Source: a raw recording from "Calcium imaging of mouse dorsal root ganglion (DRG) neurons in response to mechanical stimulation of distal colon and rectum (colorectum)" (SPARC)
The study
The authors image dorsal root ganglia (DRG) kept alive ex vivo and still connected to the mouse distal colon and rectum. They apply mechanical stimuli (distension, mucosal shear) and then chemicals to the colorectum, to characterize the chemosensitivity of its afferents and locate them among the thoracolumbar and lumbosacral DRG.

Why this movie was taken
It is one of many recordings, not chosen for what it shows. It films the L5 DRG of a female mouse (25.9 weeks, saline group) in widefield. VGLUT2 sensory neurons express GCaMP6f, brighter when calcium rises; only a small share of a ganglion's neurons serve the colon. From the file name, the stimulus is probably graded distension (steps from 15 to 60 mmHg); onset times are not recorded. Top: fluorescence, reduced in size. Bottom: same field, aligned, each spot's rise over baseline relative to its surroundings (black none, white 4%), lightly smoothed. This panel hides field-wide changes; focus shifts, movement or debris can light it up, and rings or crescents are probably dust. 175 frames, about 35 s (timed from this mouse's other recordings), one in 12 kept, so brief events can be missed. Scale not recorded.

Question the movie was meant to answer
Do any neurons in this ganglion change their calcium signal during the recording, and if so where and when?

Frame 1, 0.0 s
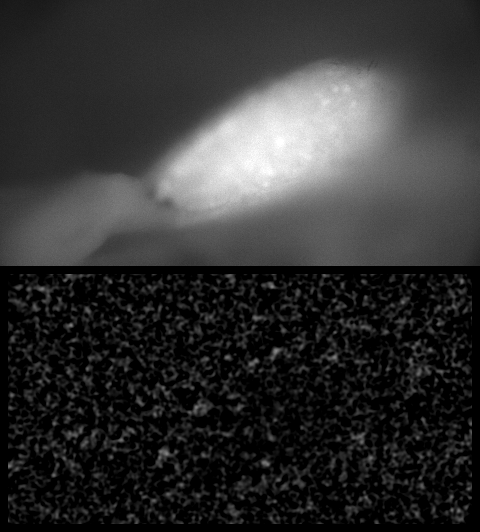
The L5 dorsal root ganglion is a packed cluster of sensory cell bodies, here an elongated bright body narrowing toward a dimmer trunk that is probably the attached nerve or root. Each neuron is pseudounipolar: one branch runs to the periphery, the other toward the spinal cord. In a colorectal afferent, stretch of the gut wall opens mechanosensitive channels in the ending and triggers spikes. Spikes that invade the soma open voltage-gated calcium channels, and GCaMP6f brightens as calcium enters, typically rising fast and decaying over a fraction of a second or longer. Distension would therefore test which somata here serve stretch-sensitive endings. Few are expected, since most L5 afferents supply the hindlimb and other somatic tissue.

At this moment the ganglion shows no convincing activity. Small round somata stand out near its broad end and along one margin, while deeper, out-of-focus neurons probably add much of the diffuse glow. Brighter somata may simply express more GCaMP6f or hold more resting calcium, so brightness alone does not mean firing. In the change map, a few faint patches overlie the ganglion, but they barely exceed speckle that is just as widespread outside it. A responding neuron should instead become a compact, soma-sized spot that rises and then fades.

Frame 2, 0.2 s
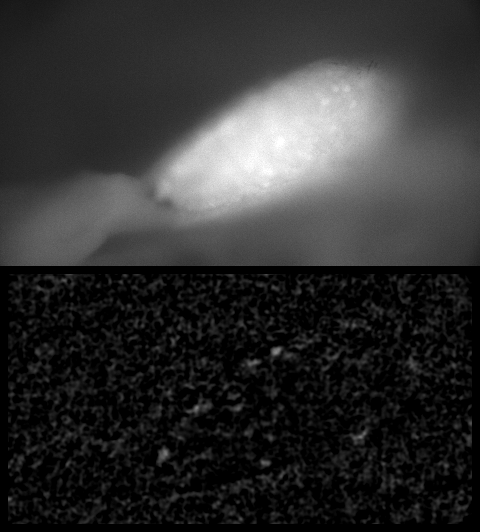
The ganglion still shows no clear evoked response, but some of the faint patches noted at the start now look like more than random noise, because they stay in place while the surrounding speckle drops. They lie along the upper margin, at the narrow end near the trunk and close to the lower margin. Since they were already present in the first frame and have not clearly grown, no neuron can be said to have started firing in this interval.

Some patches are roughly compact, so a few somata could hold calcium slightly above the baseline, perhaps from ongoing discharge. For the edge patches a static offset is at least as likely: the tissue does not move between these frames and the broad-end somata stay equally sharp, but if the ganglion lies slightly away from the position that sets the baseline, its borders and any dust would light up without firing. A rise and decay confined to one soma, without matching changes along the margin, would favour spiking.

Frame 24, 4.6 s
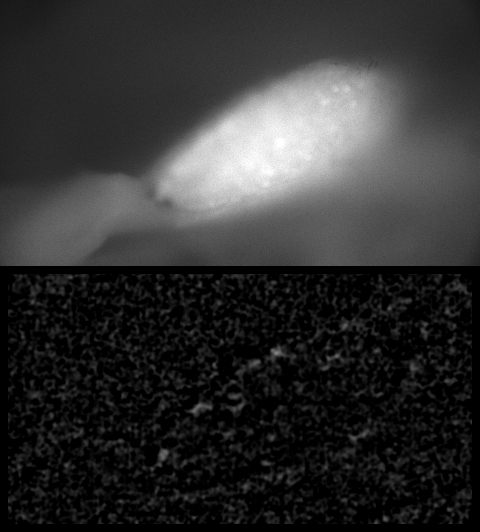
One neuron near the lower margin now gives convincing calcium transients while the ganglion holds still. Its compact, soma-sized signal climbs from about 2% to just over 4% above baseline at 1.4 to 1.8 s, falls back by 2.6 s, rises again to about 3% at 3.0 to 3.2 s, and shows a smaller, uncertain bump near 3.9 s. The tissue's position stays fixed to within about one hundredth of a soma's width throughout, and the upper-margin patches and crescents hold nearly steady, so movement or refocusing cannot account for these rises.

In other DRG recordings one action potential usually lifts GCaMP6f by more than 3%, and the signal returns to baseline in 1 to 2 s [PMC6513768]. One or a few spikes per transient would therefore be enough, with the calcium then buffered and pumped out. The faint signal before and between the peaks could be leftover calcium or a small static offset. Nothing shows yet whether gut stretch drives the cell, and it may not supply the colon. The persistent patches look more like edge or dust effects, and no other neuron clearly joins in.

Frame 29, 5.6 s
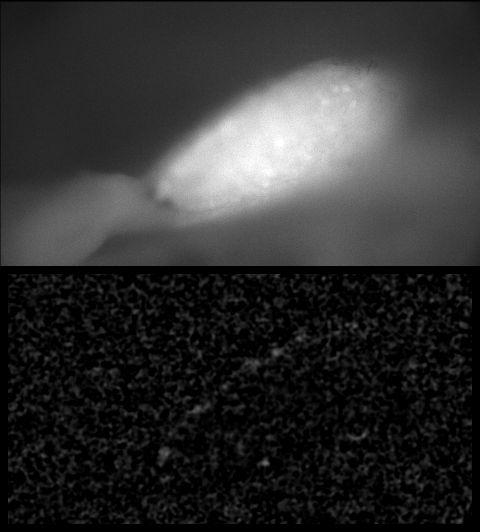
The lower-margin neuron probably admits calcium again just as the whole preparation starts to move. Its signal is near baseline at 4.8 to 5.0 s and returns to about 2% at 5.4 to 5.6 s in the same place, well below the peak near 1.6 s. After near-silence, a rise in the same soma fits one or a few more spikes, but because the tissue is now shifting, a contribution from movement cannot be excluded.

From about 4.8 s the ganglion and trunk shift together, by roughly an eighth of a small soma's width. The upper-margin patches weaken and spread into a thin line tracing the border, and the crescents fade, as displacement would produce. The same shift comes at nearly the same time in a second distension recording from this mouse, so the first distension step probably starts here and tugs the tissue through the nerve. The neuron's largest transients came before this, so they were probably ongoing activity rather than a response to the step. No other soma shows a convincing transient.

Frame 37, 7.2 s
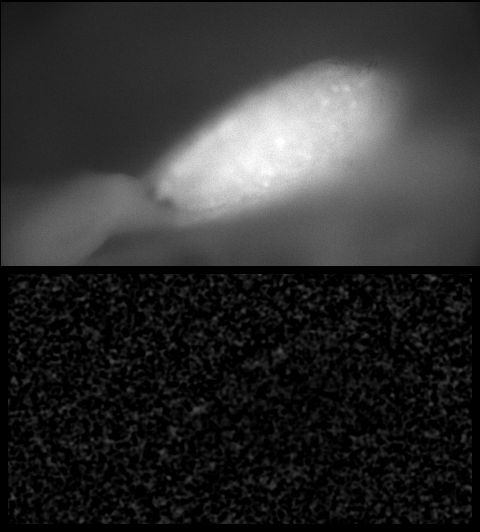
The lower-margin neuron probably gives one more small calcium transient and then returns to baseline while the tissue moves further. Its signal fades from 5.6 s to baseline at 6.0 to 6.2 s, comes back in the same place to about 2% at 6.4 to 6.6 s, as large as the rise near 5.5 s, and is gone by 7.0 s. One or a few spikes would suffice, but the tissue makes another small jump around 6.6 s, so I would not count this as a firm transient.

The patches on the upper margin and beside the trunk dwindle over the same seconds. By 7.2 s the ganglion lies about a quarter of a small soma's width from where it started, and these signals fade as it leaves that starting position, which fits displacement rather than calcium leaving separate cells. If this shift marks a distension step, as its timing suggests, the step recruits no other soma and does not strengthen the one active neuron.

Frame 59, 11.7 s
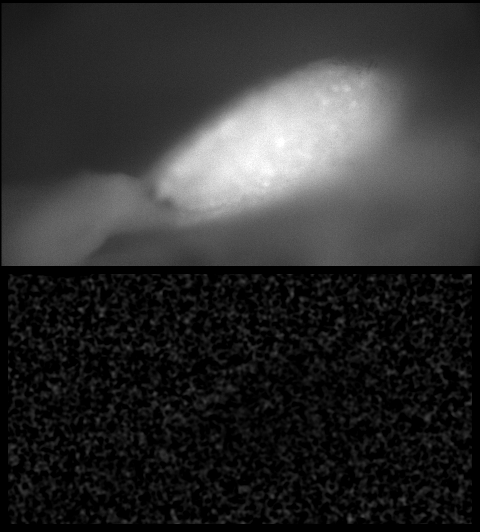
The ganglion is held displaced until about 9.7 s, springs partway back toward its starting position by 10.3 s, and is pulled away again, further than before, from about 11.5 s. The upper-margin and trunk-side signals return at 9.9 to 10.9 s, when the tissue lies nearest its starting position, and vanish by 11.7 s as it is pulled away. Separate neurons would not trace the outline in this way. The hold lasted about 5 s, the length of one distension step in the group's published protocol [PMC6513768], so this is probably the end of one step, a short release and the start of the next.

The lower-margin neuron stays near baseline apart from a rise of about 1% at 9.3 to 9.7 s in exactly its place. It appears before the release, while the tissue is still, so it could be a weak transient, but it is close to the noise. Neither the held displacement nor the release is accompanied by a convincing response in any other soma.

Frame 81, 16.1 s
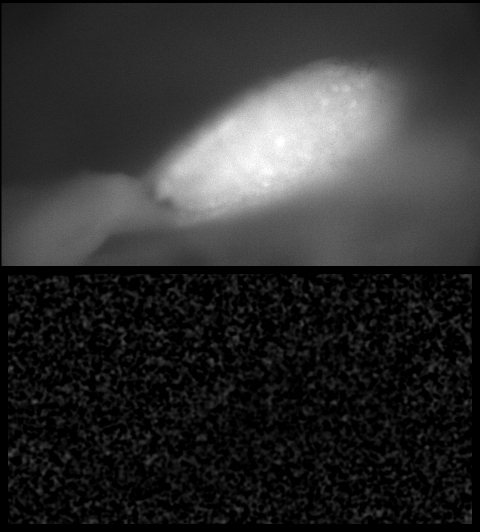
The ganglion is held still in its displaced position from 11.7 to 16.1 s, and no neuron answers with a sustained calcium rise. The lower-margin neuron shows at most two flickers of under 2%, at 12.3 to 12.5 s and again at 12.9 s, in its own place. They are near the limit of the noise, so they could be single spikes but do not establish firing. The margin and trunk-side signals stay faint.

This silence is fairly informative, because the tissue moves by less than a hundredth or so of a soma's width, speckle is lower over the bright ganglion than around it, and a rise like the one near 1.6 s should stand out. The hold lasts nearly 5 s and recurs at almost the same time in a second recording from this mouse, so distension is probably under way. If so, it is not driving sustained, detectable discharge in the visible somata, although brief, sparse or deep firing could be missed.

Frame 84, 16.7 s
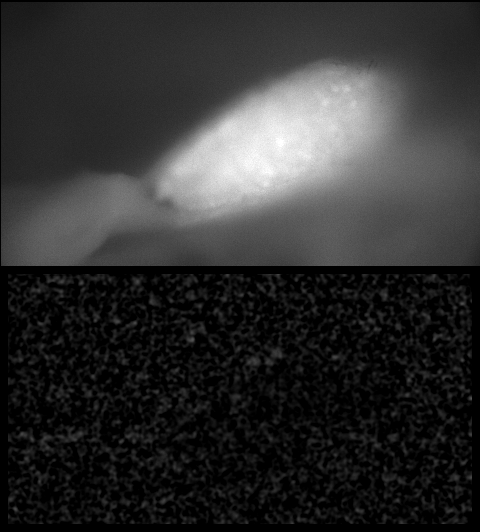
The ganglion moves partway back toward its starting position from about 16.3 s, and no neuron shows a convincing calcium transient. Two faint adjoining patches emerge on the upper margin by 16.5 s and persist at 16.7 s, while a weak streak appears along the upper edge of the trunk. Another faint spot lies outside the ganglion, where there are no somata to fire. The upper-margin patches sit where patches stood at the start of the recording and in the previous move back, so they mark the tissue's position rather than spiking. The small somata at the broad end are no sharper than before, so a focus change is not needed.

The hold that ends here lasted nearly 5 s, so this is probably the release of a distension step, with the colon relaxing its pull on the nerve. The lower-margin neuron remains silent through it. A weak response among the upper-margin patches is not strictly excluded, but a rise that outgrew the other edge signals would be needed to support one.

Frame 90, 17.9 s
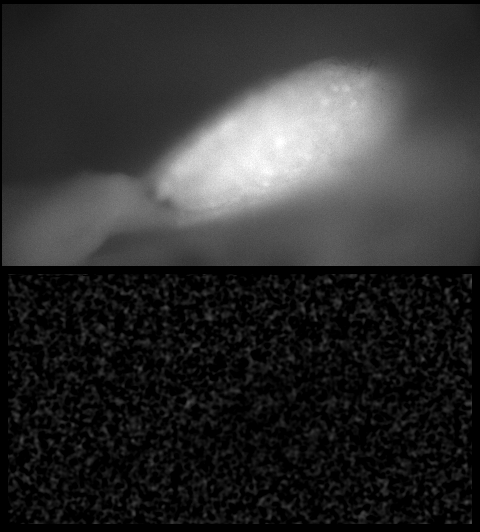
The ganglion rests in its partly released position until about 17.7 s and is then abruptly pulled away again at 17.9 s, and no neuron produces a convincing calcium transient. The two upper-margin patches are lost by 16.9 s without growing, and the trunk streak fades by about 17.1 s, so neither supports firing.

A compact spot appears at the ganglion's narrow end beside the trunk, holds from 17.1 to 17.5 s and is nearly gone by 17.7 s. A soma firing a few spikes could produce that, but the spot barely exceeds speckle and sits where a patch stood at the start of the recording and returned at about 10 to 11 s, when the tissue again lay nearer its starting position. Another faint spot lies on the nearby upper margin. Position is therefore the better reading. The new pull comes about 6.5 s after the previous one, as the next distension step would if steps alternate with short releases. The lower-margin neuron stays silent, so there is still no sign of an evoked response.

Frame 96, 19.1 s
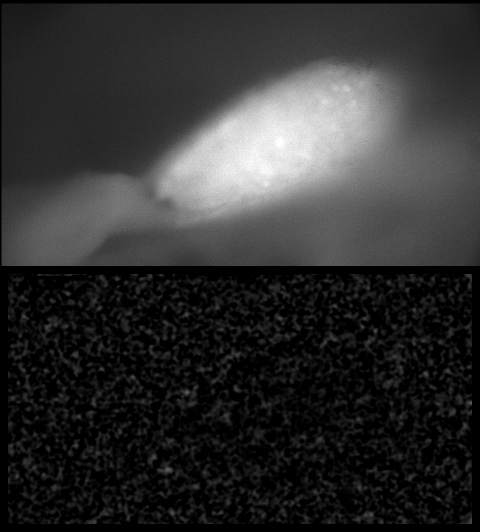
The ganglion and trunk are held together in a displaced position from about 18.5 s, and no neuron produces a convincing calcium transient. Two small adjoining patches emerge around the dark cleft between ganglion and trunk by 18.3 s, and the stronger is clearest at 18.7 to 18.9 s and still present at 19.1 s. They hold their place over several frames, so they are more than speckle. A small soma firing repeatedly with the stretch would also be expected to brighten now, so they deserve caution.

But they lie in the dark gap itself rather than over a visible soma, and they grow as the cleft becomes slightly less dark and less sharply outlined. A faint line along the upper margin at 18.5 to 18.7 s and a weak patch at the broad end's edge overlap them in time, again pointing to tissue position or tilt. The trunk and ganglion shift by nearly the same amount, so the narrow end is not sliding far against its trunk. If a distension step began at 17.9 s, the lower-margin neuron does not respond to it.

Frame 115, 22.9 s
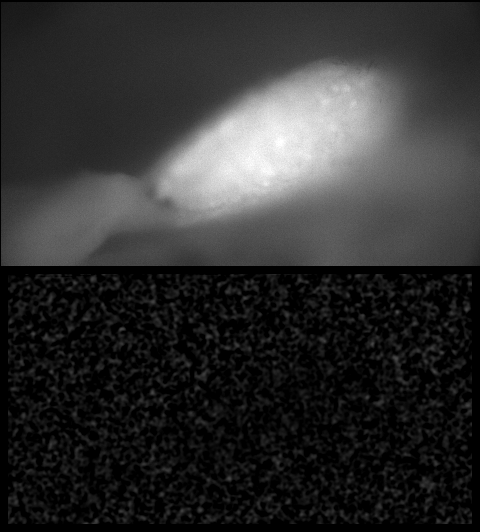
The ganglion stays displaced until about 22.7 s and moves partway back by 22.9 s, and no neuron produces a convincing calcium transient. The two patches flanking the dark cleft persist through the hold and are still strong at 22.5 to 22.7 s, then are lost in a single sampled step. A plateau of nearly 5 s could in principle be sustained firing, as a slowly adapting stretch afferent might show during a held distension, and the hold probably is a distension step.

The offset argues against that. The stronger patch falls from nearly 3% to zero within 0.2 s, together with the tissue's return, whereas GCaMP6f in DRG somata usually takes 1 to 2 s to clear [PMC6513768]. Patches at the broad end's edge from 20.3 s and a faint line on the upper margin at 21.7 s also go with it. These signals therefore follow tissue position. The lower-margin neuron stays near baseline, so this step probably recruits no visible soma.

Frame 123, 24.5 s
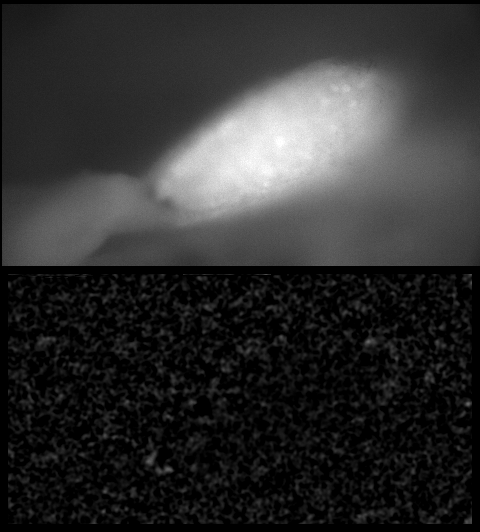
The ganglion rests quietly in its partly released position from 22.9 to 24.3 s, then is pulled away again at 24.5 s, to at least its largest offset so far, and no neuron produces a convincing calcium transient. The two patches flanking the dark cleft return together at 24.5 s, after being absent at 24.3 s. This onset is fast and could by itself suit spikes in one or two somata.

Yet a spot appears in the same frame at the upper edge of the broad end, and a faint patch lies well outside the ganglion, where there are no somata. A small bright spot also sits beside a smooth dark one on the upper margin, a pairing expected when an edge or dust speck shifts. The whole field moves in this frame, trunk and ganglion together, by about a quarter of a small soma's width. The recurrence of the cleft patches with each pull strengthens the position reading. The pull again comes about 6.5 s after the last, so it is probably the next and stronger distension step. The lower-margin neuron stays silent as it begins.

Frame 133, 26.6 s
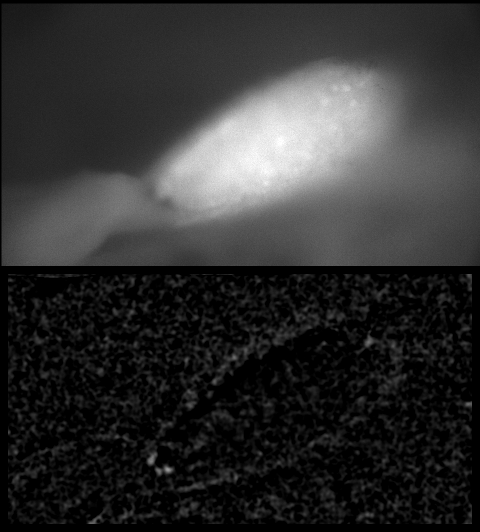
The ganglion is held at its largest displacement from 24.5 s, about half a small soma's width from where it started, and no neuron produces a convincing calcium transient. The two patches flanking the dark cleft brighten between 24.5 and 24.9 s, then hold to 26.6 s. They are joined from 24.9 s by a thin line on the trunk's upper edge, a streak along the ganglion's lower margin and the persisting spot at the broad end, a pattern set by the tissue's outline rather than by scattered cells. A stronger distension step pulling through the nerve could do this.

At 26.6 s something different begins. The upper part of the broad half dims by about 1%, which widens the dark band just inside the upper margin and the bright band beyond it, although the ganglion has not moved further. A passing shadow or a change in illumination is more likely than a fall in calcium. The lower-margin streak is drawn out rather than soma-sized, so it does not revive the early active neuron. A distension-evoked neuronal response remains unsupported, although small transients near the borders would now be hard to recognise.

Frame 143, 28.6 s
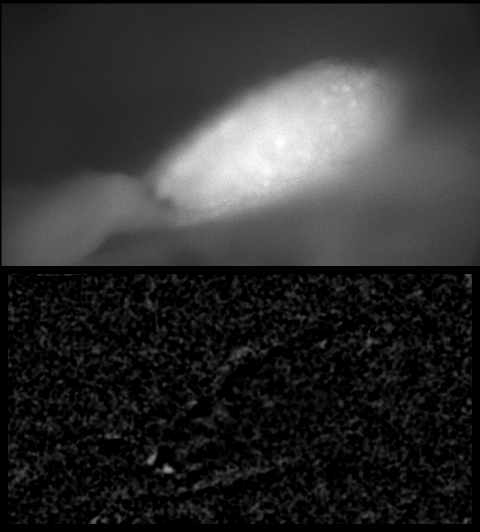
The ganglion stays held in nearly the same displaced position, while a brief dimming sweeps over it and clears, and no neuron produces a convincing calcium transient. The dimming starts in the upper broad half at 26.6 s, covers nearly the whole ganglion at 1 to 2% by 26.8 to 27.2 s, and is gone by 27.4 s. It makes the upper-margin band and its dark partner strongest at about 27.0 s by contrast with the surroundings, so that peak is not a peak of movement. Hundreds of neurons could hardly restore their calcium together within 0.2 s, so a shadow from something drifting above the ganglion, or an illumination change, is more likely.

At 27.4 to 27.6 s a small dark spot paired with a bright one appears at the broad end's edge and goes, as drifting debris might; it is too brief and too lopsided to count as a soma firing. The cleft patches barely change, as expected while the tissue remains displaced. The lower-margin streak stays elongated, and the early active neuron shows no rise. A distension-evoked response remains unsupported.

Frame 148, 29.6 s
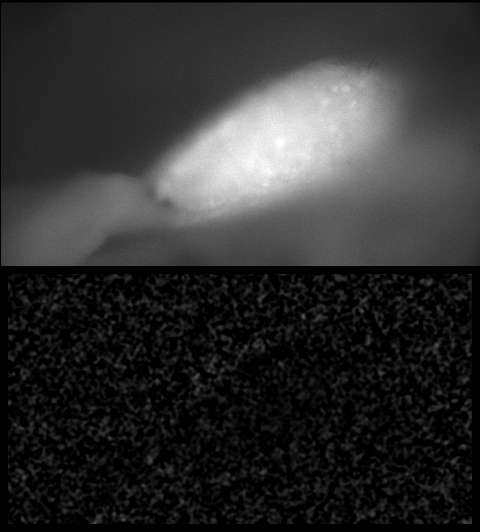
The ganglion is released abruptly between 29.4 and 29.6 s, and no neuron produces a convincing calcium transient. Until then it stays held away, with the upper-margin band strengthening at 29.0 to 29.2 s and the cleft patches and lower-margin streak still present. By 29.6 s these signals are almost gone together, along with the spot at the broad end, leaving a faint trace at the cleft. The tissue comes only part of the way back: it still lies about a quarter of a small soma's width from where the recording began.

The stronger cleft patch falls from 2.5% to zero in 0.2 s. GCaMP6f in DRG somata usually needs 1 to 2 s to return to baseline [PMC6513768], and separate neurons would not clear calcium in step with the tissue's borders, so displacement explains the long plateau better than firing. The hold lasted 5 s, so this is probably the end of a distension step, with the pull on the nerve let go. No soma stays raised once the borders clear, so even this largest pull probably evoked no detectable discharge.

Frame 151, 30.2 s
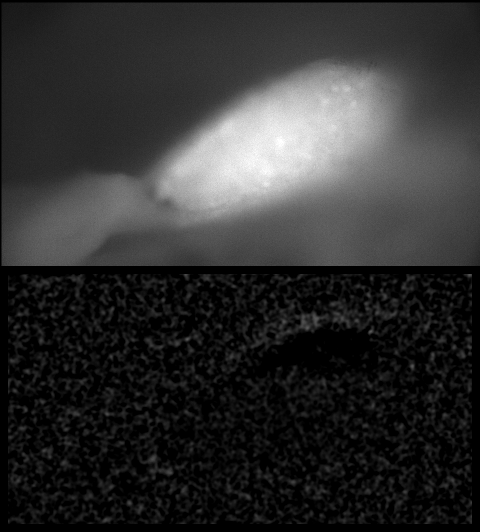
The ganglion holds still after its release, but a dimming begins at the upper side of its broad end, and no neuron produces a convincing calcium transient. A dark zone appears just inside the upper margin by 30.0 s and widens by 30.2 s, when the upper broad half is about 1.5% dimmer. A diffuse bright band lies along and beyond the border, largely because that rim is now compared with a darkened neighbour.

The tissue's position does not change from 29.6 to 30.2 s, and the small somata at the broad end keep nearly the same sharpness, so sliding, tilting or refocusing is not supported. A fall in calcium across many neurons at once would be surprising. A shadow from something drifting above the ganglion fits better, and a similar brief dimming crossed it near 27 s. The cleft beside the trunk shows only faint traces, and the lower-margin streak does not return. The early active neuron stays silent, and a distension response remains unsupported, although weak firing under the dark zone could be hidden.

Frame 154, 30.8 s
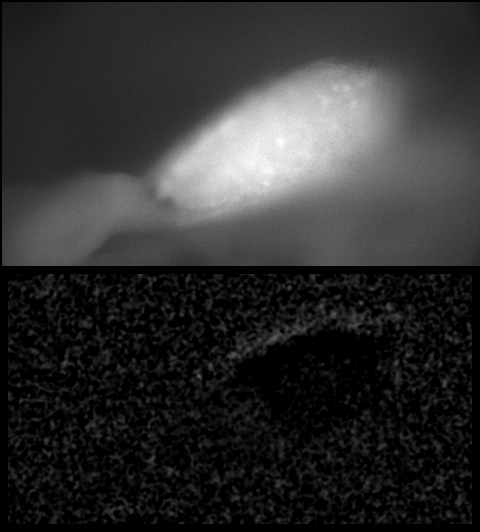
The ganglion's dimming spreads from the upper margin through much of its broad half, and no neuron produces a convincing calcium transient. By 30.8 s the upper broad part is about 2% dimmer than at 29.8 s, and the bright rim has lengthened toward the narrow end, which itself is not dimmed. The spread is smooth and ignores the outlines of individual cells.

The tissue barely moves, apart from a small shift in the last frame, and the broad-end somata lose only a percent or so of their contrast, so defocus or tilt explains little of this. Light outside the ganglion does not fall with it, so the lamp did not simply dim; an out-of-focus object drifting over part of the ganglion is the likelier cause. A shared fall in resting calcium that advances as a front through the ganglion is hard to reconcile with neurons that mostly act independently. The cleft patches and lower-margin streak do not return, and the early active neuron shows no renewed rise. A distension response remains unsupported, but a small transient in the broad-end somata could be masked.

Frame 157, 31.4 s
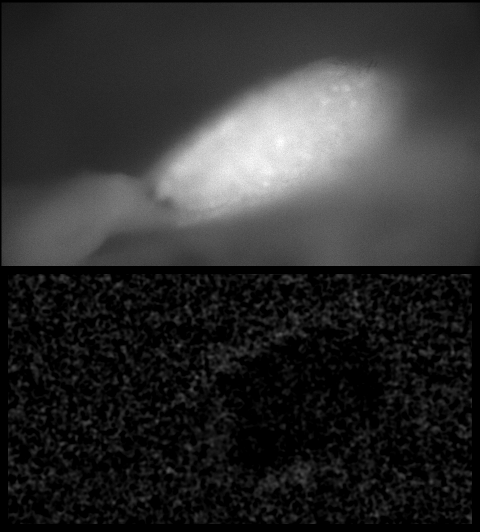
The ganglion's dimming now sweeps across its width, and no neuron produces a convincing calcium transient. The darkest part lies under the upper margin at 30.8 to 31.0 s, spreads through the middle by 31.2 s and reaches toward the lower margin by 31.4 s, at about 2% below the level before it began. The upper border band fades, surviving longest toward the narrow end, while a diffuse glow appears just beyond the lower margin, where it is too broad and too far out to be the early active soma.

The ganglion stays in place during the sweep and its narrow end is spared, so rolling or refocusing of the whole ganglion is unlikely. An out-of-focus shadow drifting over it fits better, with the bright rims created by comparison with the darkened tissue. A travelling fall in calcium is unlikely: DRG somata have no conventional synapses with one another, and although some couple to neighbouring cells' satellite glia in older mice [PMC9916822], that involves a minority of neurons. No distension response is supported, and weak firing under the dark zone could be hidden.

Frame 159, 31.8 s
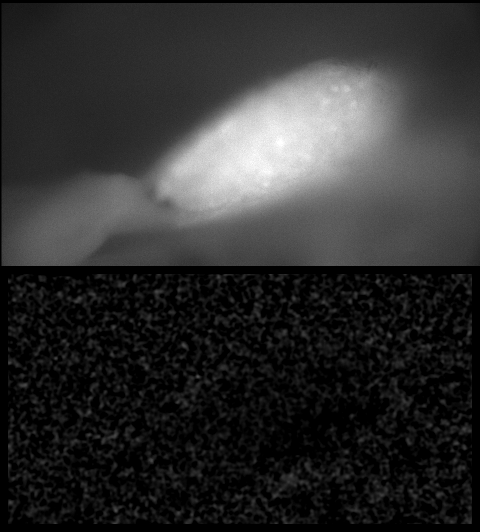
The ganglion's dimming completes its crossing and fades, and no neuron produces a convincing calcium transient. The upper half is already recovering by 31.6 s, while the darkest zone lies toward the lower margin. By 31.8 s only a weak remnant persists on the lower side of the broad half. The glow beyond that margin, still clear at 31.6 s, weakens with it.

A one-way sweep, with recovery trailing behind it, supports an out-of-focus shadow drifting across. The recovery in the upper half takes only a few tenths of a second, and small somata at the broad end keep their places and remain distinct, which argues against a roll of the tissue. Calcium falling and recovering in this order across neurons that mostly act independently is unlikely. At 31.8 s the whole field also shifts slightly away again.

As the shading lifts, no soma in the upper half stands out, so sustained strong firing was probably not hidden there, but brief bursts could have been. The early active neuron shows no separate rise, and a distension response remains unsupported.

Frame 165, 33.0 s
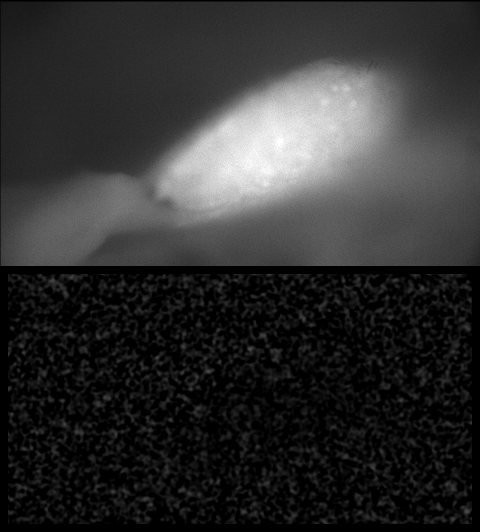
The ganglion loses the last of its shading and then moves back toward its starting position, and no neuron produces a convincing calcium transient. The dimming on the lower side of the broad half, and the glow beyond that margin, are essentially gone by 32.0 s. The tissue stays displaced until about 32.8 s and drops back by 33.0 s, to within about an eighth of a small soma's width of where it began. A few faint flecks near the upper margin at 33.0 s accompany that return and barely exceed speckle.

Small somata at the broad end keep the same sharpness, so focus has not measurably changed. With the shading gone, the early active neuron and the somata it covered all sit near baseline. None shows the lingering calcium that strong, sustained firing might have left, although brief bursts could already have cleared. The four 5 s holds earlier in the recording probably were the distension steps, so this silence more likely reflects a lack of detectable distension-sensitive cells here than a stimulus that never came.

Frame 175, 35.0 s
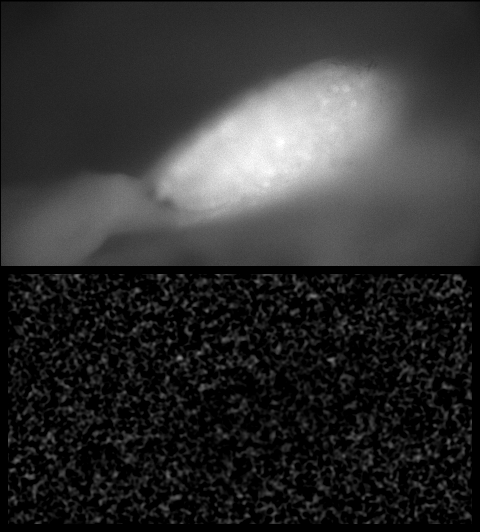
The ganglion ends the recording quiet and close to its starting position, with no neuron producing a convincing calcium transient. Faint upper-margin and narrow-end signals return after 33.2 s, at under about 1%, in the places they held early on, so they mark the tissue's return rather than firing. At 35.0 s speckle strengthens across the whole field, as in the first frame and including where there are no somata, which points to noise rather than calcium.

Over the whole recording, the lower-margin neuron is the only convincing one: clear transients near 1.6 and 3.1 s while the tissue was still, weaker ones until about 6.6 s, and doubtful flickers near 9.5 and 12.5 s. Its strongest activity preceded the first probable distension step, and it did not follow the later ones, so it was probably discharging spontaneously and winding down. Four holds of about 5 s, matching the published steps of 15 to 60 mmHg [PMC6513768], moved the ganglion without recruiting a visible soma. That is plausible, since only 7 of 791 colorectal afferents in that study lay in L5, but brief, deep or movement-masked firing could have been missed.

